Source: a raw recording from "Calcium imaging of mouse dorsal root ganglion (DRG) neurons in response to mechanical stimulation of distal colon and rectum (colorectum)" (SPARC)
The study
Colorectum, spinal nerves and T12 to S1 DRGs are kept connected ex vivo in warm Krebs solution. The collection was made to characterise colorectal afferents' sensitivity to acidic hypertonic solution and inflammatory soup and map them across DRGs; mechanical stimuli (distension, mucosal shear) came first.

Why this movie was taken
It is one of many recordings, not chosen for its content. It shows the T12 DRG of a male mouse (26.4 weeks, zymosan group; the record does not explain the group). VGLUT2 sensory neurons express GCaMP6f (brighter when calcium rises). The stimulus, inferred from the file name, is probably graded distension (15 to 60 mmHg); onset times are not recorded. Top: widefield fluorescence, reduced in size. Bottom: same field aligned, each spot's rise over baseline relative to its surroundings (black none, white 4%), lightly smoothed; whole-field changes are hidden, and focus shifts, movement or debris can light it up. Rings or crescents are probably dust. 175 frames cover about 34 s (timing from this mouse's other recordings); one frame in 16 was kept, so brief events may be missed. Scale unknown. Only a small share of a ganglion's neurons serve the colon.

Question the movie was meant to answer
Does calcium change in any T12 neurons during the recording and, if so, where and when?

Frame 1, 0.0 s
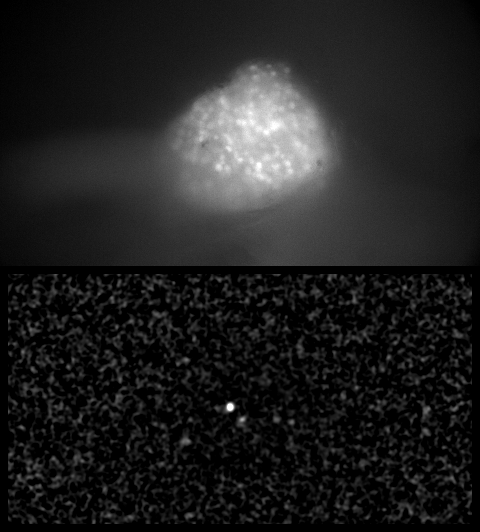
The T12 ganglion holds the cell bodies of sensory neurons whose axons split, one branch running to peripheral tissue and the other to the spinal cord. Colonic afferents at this level generally travel in the splanchnic nerves. Stretch of the gut wall opens mechanically gated channels in their endings, and action potentials travel past the soma, where voltage-gated channels admit calcium. GCaMP6f reports that calcium, rising quickly and fading over hundreds of milliseconds or longer after firing, so it stands in for spikes. The probable distension series asks which few neurons here are driven by the colon.

The packed somata fill the ganglion, and a blurred band leaving one side is probably its nerve or root. Their uneven resting brightness probably reflects indicator level, depth and resting calcium, so a bright cell is not necessarily a firing one.

One soma-sized spot inside the ganglion already stands at or above 4% over baseline, most simply a neuron with raised calcium. A weaker neighbour and a fainter spot near the ganglion's edge may also be raised; most other cells show nothing above noise. With stimulus onset unknown, the strong cell could be firing spontaneously, answering distension or recovering from earlier activity. Its time course should help separate a transient from a focus artefact.

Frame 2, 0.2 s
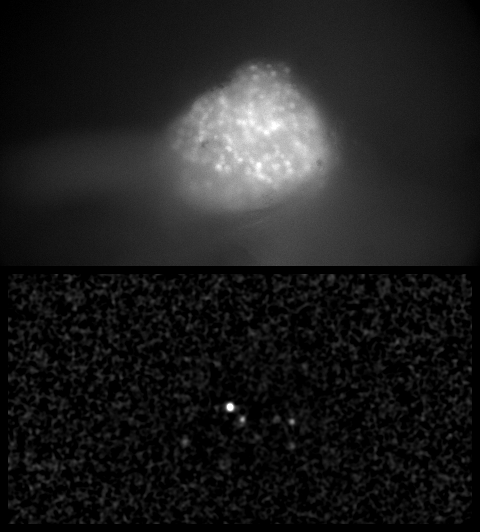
The strongly raised neuron keeps its calcium high, and its smaller neighbour is still raised at the same place, which makes random noise a poor explanation for either. A fifth of a second is short beside GCaMP6f decay in a soma, so this could be continued firing or the tail of an earlier burst. The strong cell is clipped at the 4% display ceiling; its own fluorescence stands about 10% above its resting level, so it carries far more calcium than the display shows.

Across the ganglion, a third soma-sized spot, barely above noise before, now stands out clearly, with a fainter one near it. Both were probably raised already: in the fluorescence itself the third cell is 2 to 3% up in the first frame and the fainter one nearly 2%. The background is quieter now, so much of their apparent gain is better detection, though a few more spikes in the third cell are possible. The weak spot near the ganglion's edge remains without growing. Most somata stay silent, so any activity is confined to scattered individual cells.

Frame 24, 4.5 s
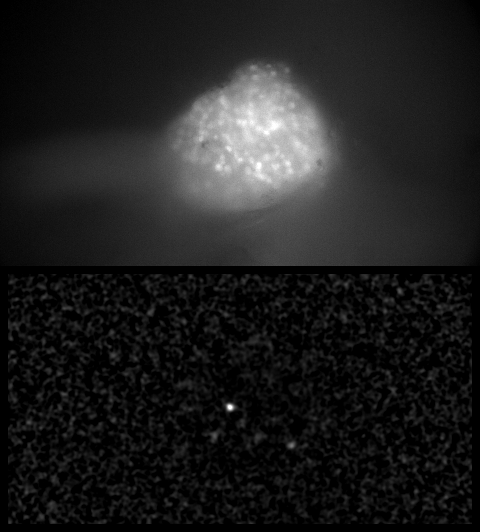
The strongly active neuron keeps its calcium high but is slowly losing it under the display ceiling. Its own fluorescence slips from about 10% above rest to 9% by 3 s and 7% now. In other recordings of mouse DRG somata, GCaMP6f usually returns to baseline within 1 to 2 s of a spike [PMC6513768], so this cell probably kept firing at a gradually falling rate, though slow clearance in a heavily loaded soma could add to it.

Other neurons follow different courses. The third cell sinks close to background over about three seconds, as expected if firing stopped and pumps cleared the calcium. The smaller neighbour loses about half its signal over two seconds and lingers weakly. The edge spot also fades. The faint cell near the third one strengthened to about 3% within a second and remains raised, so it meets the earlier test of persistence. Two weak spots have emerged later among the somata and remain tentative.

Such unsynchronised changes favour individual activity over a common shift, and the sharpness of the somata has not measurably changed, so focus drift is unlikely to explain them. Nothing yet ties any cell to distension.

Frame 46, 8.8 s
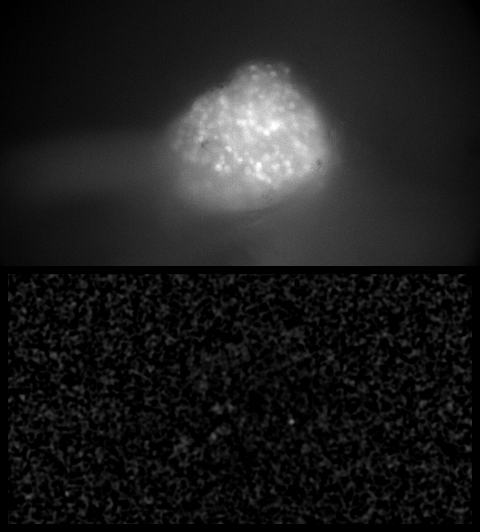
The strongly active neuron is now clearing its calcium: its fluorescence falls from about 7% above rest at 4.5 s to about 2% now, halving in roughly three seconds. A single-spike signal in these somata usually clears within 1 to 2 s [PMC6513768], so firing probably tapered off rather than stopping at once, with pumps, exchangers and mitochondria removing what had accumulated.

The third cell takes up calcium a second time. It had reached background near 3 s, climbs from about 5 s, stands out clearly again by 6.6 s at exactly its earlier place and remains raised at about 3%. This return supports a real, intermittently firing neuron. The cell near it fades gradually and is weak by 8 s. One of the tentative late spots strengthens, peaks near 8 s and weakens again, so it is probably a real neuron with its own modest transient. The strong cell's neighbour, perhaps together with a soma touching it, rises slightly around 6.6 s, while another spot beside the strongest cell stays faint.

These opposed time courses weaken focus drift as a common explanation. They resemble scattered, independent firing more than a shared response, though differing distension thresholds and adaptation could also stagger colonic neurons.

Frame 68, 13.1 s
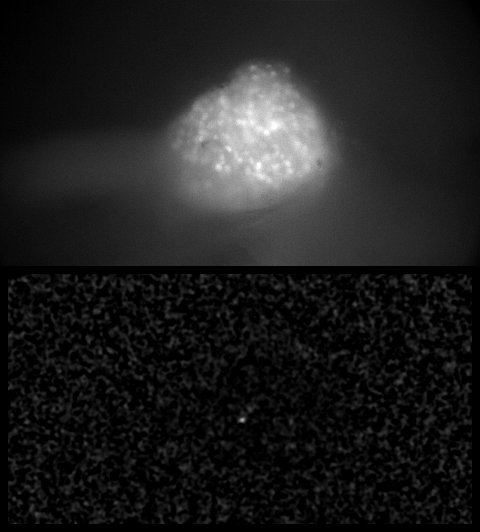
The strong cell's smaller neighbour takes in calcium a second time, now abruptly and more strongly than at the start. It had faded to background by 10.0 s, starts up by 10.4 s, stands out strongly by 10.9 s, is brightest around 11.7 to 12.3 s at nearly 5% above rest, and has dimmed by 13.1 s. The position matches its earlier signal, so this is the same neuron firing again. A rise within about 0.7 s, a peak held for over a second and a slower fall fit a train of action potentials opening somatic calcium channels, then clearance as firing slows. Because its onset is visible, this is the clearest transient so far. A stationary signal confined to one cell makes a focus shift or drifting debris less likely.

The strong cell beside it does not join in and stays near background, which argues against the two being tightly coupled. Earlier weak spots sink into noise by about 10.9 s, while the third cell stays raised through 12.5 s and dims by 13.1 s.

The neighbour could be a colonic afferent answering a pressure step, but without stimulus timing spontaneous firing is just as possible. No group of cells joins it.

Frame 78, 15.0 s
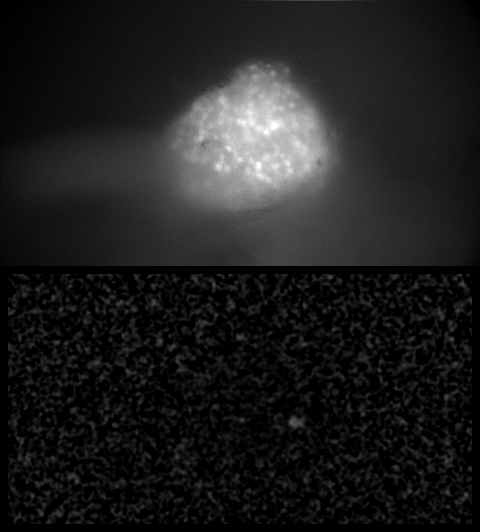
The neighbour neuron is clearing its calcium as another site takes calcium up. It falls from a clear signal at 13.1 s to faint by 14.1 s and almost background now. Its second transient therefore lasted about four seconds, longer than the 1 to 2 s of a single-spike signal [PMC6513768], consistent with a train of a second or two followed by extrusion and buffering.

The other signal lies beside the third cell, about one soma width nearer the ganglion's opposite flank. It is close to background at 13.1 s, emerges from about 13.7 s, is clear by 14.1 to 14.5 s and persists at 15.0 s. It is weaker and broader than the compact cells. Its centre is displaced from the third cell, whose own signal had dimmed, so an adjacent, probably deeper soma is the best reading. A second small spot, clearest at 14.1 s and weak by 15.0 s, sits exactly where the faint cell near the third one had been active earlier, so that neuron has probably fired again briefly.

The handover again suggests separate firing. Staggered distension thresholds remain possible, and a local focus change could contribute to so diffuse a signal.

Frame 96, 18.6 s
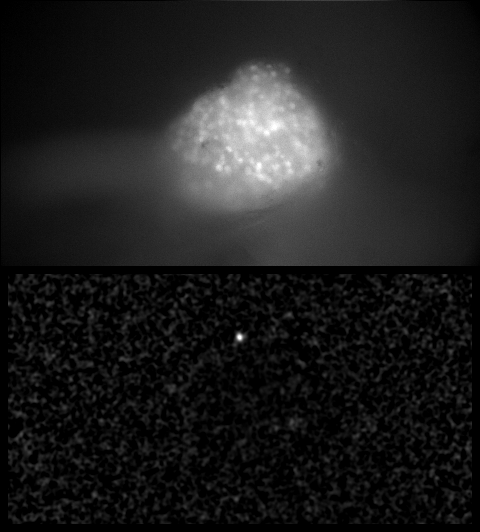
A neuron at the ganglion's margin, in the small cap of somata, is loading with calcium and now reaches roughly the display ceiling. A weak flicker at its place around 15.8 to 16.4 s may have been a first few spikes, but the tissue there is dim and the signal noisy. It is no clearer than noise at 16.8 s, distinct at 17.4 s, stronger at 18.0 s and strongest now. This climb over more than a second is more gradual than the abrupt rise near 10.9 s, and probably reflects repeated spikes whose calcium entry outpaces clearance. The compact signal grows in place, making drifting debris unlikely, and no group of somata rises with it.

Near the opposite flank, the third cell probably joins its broader partner. The signal's centre moves back onto the third cell's position and tightens by about 16 to 17 s, with the partner still dimly raised beside it. Both hold until about 17.4 s, then fade to a faint trace, so two adjacent neurons explain this site better than one deep soma. Small spots beside and below it at 17.4 s do not last, so they could be brief calcium rises or a momentary movement artefact.

The marginal neuron could be a colonic afferent recruited by rising pressure, but its spontaneous firing would look the same.

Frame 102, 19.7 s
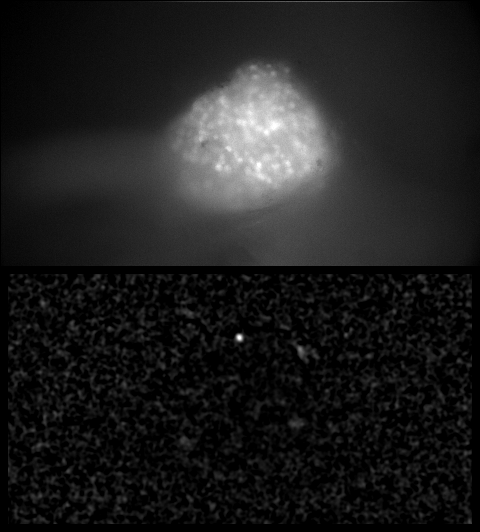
The marginal neuron holds its calcium high, staying near the display ceiling throughout the 1.1 s since its climb. Its own fluorescence edges up from about 7% to about 8% above rest, so calcium entry at least balances clearance and firing has probably continued. The signal stays compact and fixed on one soma in the cap, so a calcium transient remains the best reading.

No other neuron convincingly joins it. The site near the opposite flank keeps only a faint, broad trace, consistent with residual calcium in a deep soma. An elongated patch on the ganglion's edge flickers at 19.0 s, vanishes, and returns at 19.7 s. Its shape, its place on a steep brightness border and its coming and going within a second favour local tissue movement over firing. The somata elsewhere stay equally sharp, so a general focus shift is not the cause. A weak spot in the blurred lower part of the ganglion, where the early edge spot had been, is also tentative.

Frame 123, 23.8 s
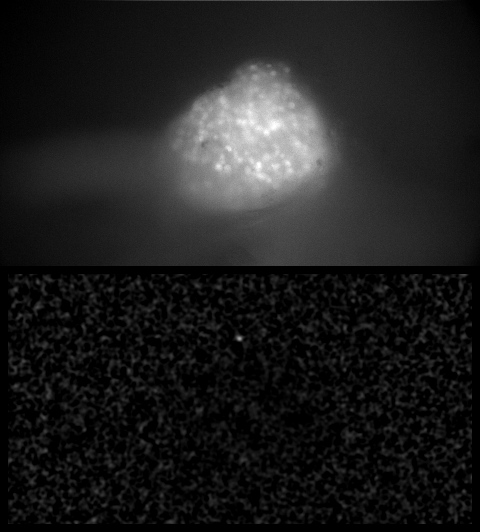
The marginal neuron sustains an intermediate calcium level before it starts to clear. Its fluorescence drops from about 8% above rest to 5 to 6% by 20.3 s, stays near that level until about 23.3 s, and is falling clearly at 23.8 s. The slightly brighter look at 22.3 to 23.1 s is not separable from noise in the fluorescence itself, so it gives no firm sign of a new burst. A plateau of about three seconds is longer than the 1 to 2 s that a spike's signal usually takes to fade in these somata [PMC6513768], which favours continued firing at a lower rate over the tail of one short burst.

No other neuron joins it strongly. A faint spot low in the ganglion from about 20.5 to 22 s sits where the cell near the third one had been active before, so it is probably another weak rise in that neuron. The elongated edge patch is gone by 20.3 s but flickers weakly again near 21.1 and 23.3 s, as brief tissue movement would, and the other weak lower spot sinks into noise. Prolonged activity in the marginal cell could be a slowly adapting response to sustained distension, but spontaneous firing remains equally possible.

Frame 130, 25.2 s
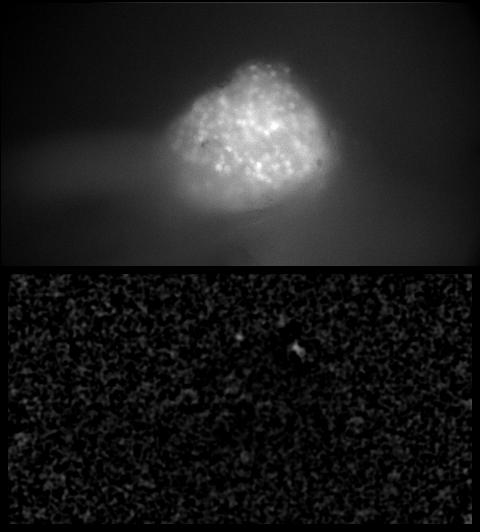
The marginal neuron is still clearing its calcium slowly. Its signal is weaker than at 23.8 s, at about 3% above rest, but well above background, and its small ups and downs are no larger than frame-to-frame flicker, so they give no evidence of new bursts. Nearly eight seconds after it rose, this long tail could reflect sparse continuing spikes or slow extrusion from a heavily loaded soma.

The ganglion's edge below the cap lights up at 24.2 to 24.4 s, is dark by 24.8 s and returns more strongly at 25.2 s. A somatic GCaMP6f transient would not normally fade and return so quickly. Its irregular shape, with paired gain and loss of light across a steep brightness border, instead favours brief tissue movement, perhaps transmitted from the preparation, as with the earlier edge patch.

A broad, faint spot low in the ganglion persists from about 23.8 s, clearest near 24.4 s. It lies where a small spot appeared briefly near 17.4 s, so a weakly active deep neuron at that site gains some support. A fainter central spot lasts about a second. Neither shows a convincing burst.

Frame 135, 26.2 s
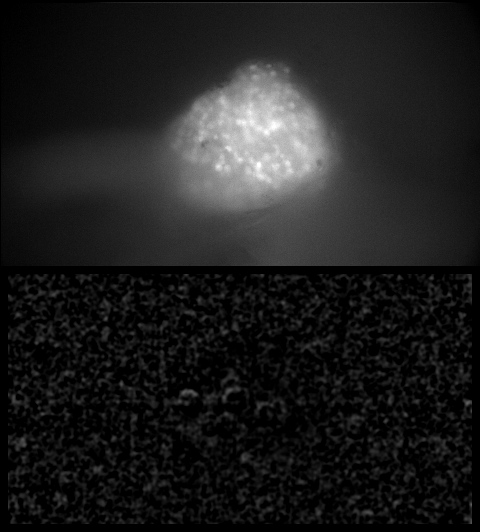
The marginal neuron's calcium signal returns to background, ending a response of nearly nine seconds. After its long tail, it weakens by 25.4 s, is only a trace at 25.6 to 25.8 s and cannot be told from noise by 26.0 s. This last drop is quicker than the earlier slow decline, as if sparse firing had stopped and pumps could clear the remaining calcium. Tissue movement could have speeded its apparent loss.

Such movement is likely: the patch on the ganglion's edge below the cap peaks at 25.4 s as a narrow streak and vanishes by 25.8 s, which is too fast and the wrong shape for a typical somatic transient. The crescents now clearer over the ganglion are probably fixed dust shifting relative to the realigned tissue, not neurons.

The faint low spot persists, clearest near 25.6 s and weaker now. Its two seconds in one place modestly support a deep, weakly active neuron. No other soma joins it.

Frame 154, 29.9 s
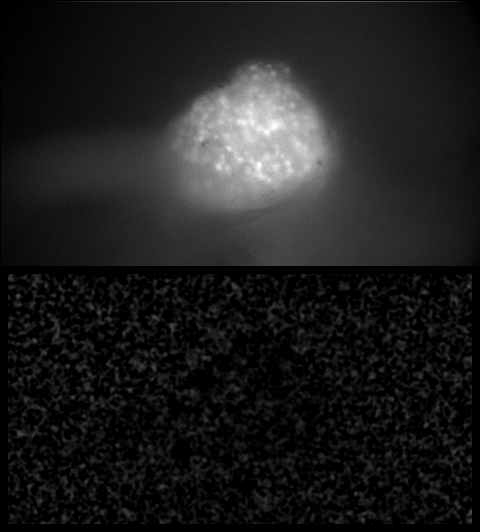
The ganglion falls quiet: no soma takes up enough calcium to stand out over these 3.7 s, and the marginal neuron stays at background, so its firing has probably stopped or become too sparse to detect. The faint low spot is lost in noise by 26.8 s. It could be a deep neuron that finished clearing its calcium, but so weak a signal never showed a convincing transient.

The crescents persist to 29.3 s and almost vanish together at 29.9 s, along with a small irregular mark just outside the ganglion. Neurons would not normally switch off in unison like that, so this supports dust and tissue that had shifted relative to each other and then returned to near their earlier alignment. No compact soma-sized signals appeared during that displacement, which modestly strengthens the reading of the earlier ones as calcium transients.

The silence could mean that distension ended, that afferents adapted, or that spontaneous firing paused. Single spikes could still be missed.

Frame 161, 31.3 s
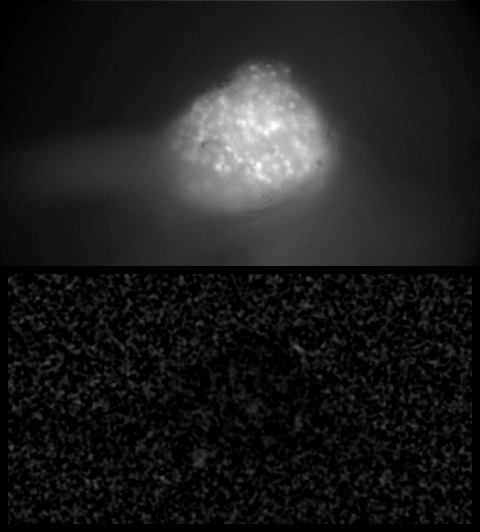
The ganglion stays almost silent, with at most slight calcium rises in one or two weakly labelled or deep neurons. A small spot near the flank away from the nerve-like band appears faintly at 30.3 to 30.9 s. It lies at the place of the broader soma beside the third cell, which was raised from about 13.7 s, so sparse renewed firing there is possible.

A broad, faint patch also emerges low in the ganglion by 30.1 s, remains weak, and is a little clearer at 31.1 to 31.3 s. It lies in the blurred lower region, several soma widths from the earlier low spot, so it is not a return of that signal. Sparse spikes in a deep soma, spread by out-of-focus light, could produce it, but a persistently dark area beside it leaves a small tissue shift or focus change just as plausible.

Faint central patches around 30.9 s do not last. The narrow streak at the margin beside the cap at 31.3 s follows a steep brightness border, so renewed slight movement fits better than a neuron firing. The marginal neuron stays at background, giving no sign of a second burst.

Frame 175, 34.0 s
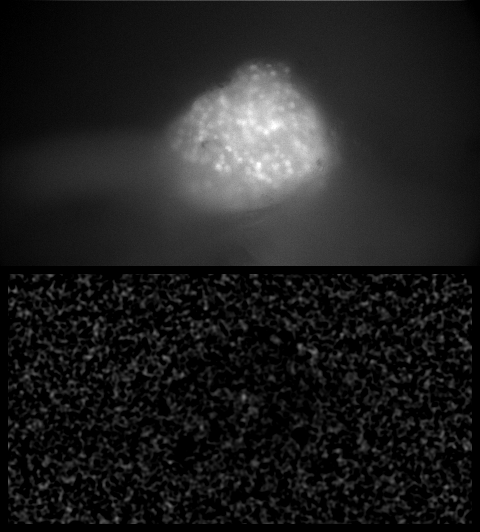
One neuron probably takes up a little calcium again as the recording ends, so the quiet spell gives way to weak, scattered activity. Toward the flank away from the nerve-like band, the broader soma beside the third cell is clear by 31.7 s, strongest at 32.2 s at about 2% above rest, lingers to 33.4 s and is lost in noise by 34.0 s, as a few spikes followed by clearance would produce. It is the same site that rose near 13.7 s, which supports a real, intermittently active neuron.

The central signal is less secure. A faint spot is present from 31.7 s, clearest near 33 s and weakening by 33.8 s, while the brighter point at 34.0 s lies two to three soma widths away, at the rim of a former dust ring and in a noisier frame. Movement could explain it.

The streak beside the cap flares into a forked shape at 31.5 to 31.7 s and is gone by 32.2 s, supporting tissue movement. The low patch disappears with it, weakening the case for a deep neuron there.

Over 34 s, a few cells showed convincing, staggered calcium signals, and some fired more than once: one was strongly raised at the start, its neighbour was raised then and again near 10.9 s, the third cell was raised repeatedly, and the marginal cell loaded from 17.4 s. Without stimulus times, neither distension responses nor spontaneous firing can be excluded.

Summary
Sensory neurons in the T12 ganglion carry signals from peripheral tissue to the spinal cord. When action potentials reach the soma, calcium enters and GCaMP6f brightens; as firing slows, pumps and buffers lower it again. Over 34 s most somata stayed silent while a few changed at different times, several of them more than once. One neuron began about 10% above rest, declined under the display ceiling to about 7% by 4.5 s and was near 2% by 8.8 s. Its close neighbour, also raised at 0 s, faded, then rose abruptly between 10.2 and 10.9 s and had nearly cleared by 15.0 s. A third cell was raised at the start, recovered, rose again from about 5 s and strengthened once more near 16 to 17 s. A broader, probably deeper soma beside it rose from about 13.7 s and weakly again near the end. A neuron in the marginal cap loaded from 17.4 s, reached about 8% and returned to background by 26.0 s. The ganglion was then nearly silent, apart from tissue movement and a low patch of doubtful origin, until the weak late signals.

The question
Yes for whether, where and when; no for why. Calcium probably changed in at least five T12 neurons: the strong one inside the ganglion (0 to about 9 s); its neighbour among the bright lower somata (at the start and 10.4 to 14.5 s); the third cell toward the flank away from the nerve-like band (at the start and about 6 to 18.6 s, dipping near 13 s); a fainter cell near it (0 to 8 s, weakly near 14 and 21 s); and one in the marginal cap (17.2 to 26.0 s). One modest transient peaking near 8 s is probably a sixth. Their compact, fixed signals, separate time courses and return to the same places argue against focus shifts or debris, and the somata stayed equally sharp throughout. The broader soma beside the third cell is likely but less certain; other weak spots are tentative. The ganglion's mean fluorescence fell smoothly by about 2.4%, as bleaching would cause, with no shared rise. The movie cannot show whether distension drove any neuron, because stimulus times are missing, and brief events could be lost.

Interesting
1. The neighbour rose abruptly and cleared in about four seconds, whereas the marginal neuron climbed over more than a second and stayed raised for nearly nine. In other DRG somata a single-spike signal fades within 1 to 2 s [PMC6513768], so both probably fired repeatedly. They may be rapidly and slowly adapting afferents, or may handle calcium differently. The difference in kinetics is fairly certain, its cause is not. Repeated pressure steps, with full-rate imaging and recordings of spikes, would separate these.

2. In another recording of this ganglion, labelled mucosal shear, the same strong neuron rose at about 6.5 s to some 10% and stayed raised for over ten seconds. Afferents answering both stretch and mucosal stroking are described in the mouse pelvic but not splanchnic pathway [PMC6288476], so spontaneous firing, or a target other than the colon, is a serious possibility; shear that also stretches the wall is another. In colitis, coupling among satellite glia and between some DRG neurons increases [PMC4602093], but here the neighbour fired again while the strong cell stayed quiet, which gives tight coupling little support. Repeats without any stimulus would test this.

3. Edge streaks at 24.2 to 25.4 s and near 31.6 s, and crescents that vanished at 29.9 s, suggest the tissue shifted and returned. Gut contraction or distension might pull on the nerve, but similar edge flickers occur in the shear recording, so they are not special to distension and bath flow could cause them. Recording pressure with displacement, and repeating with the gut relaxed, would tell.

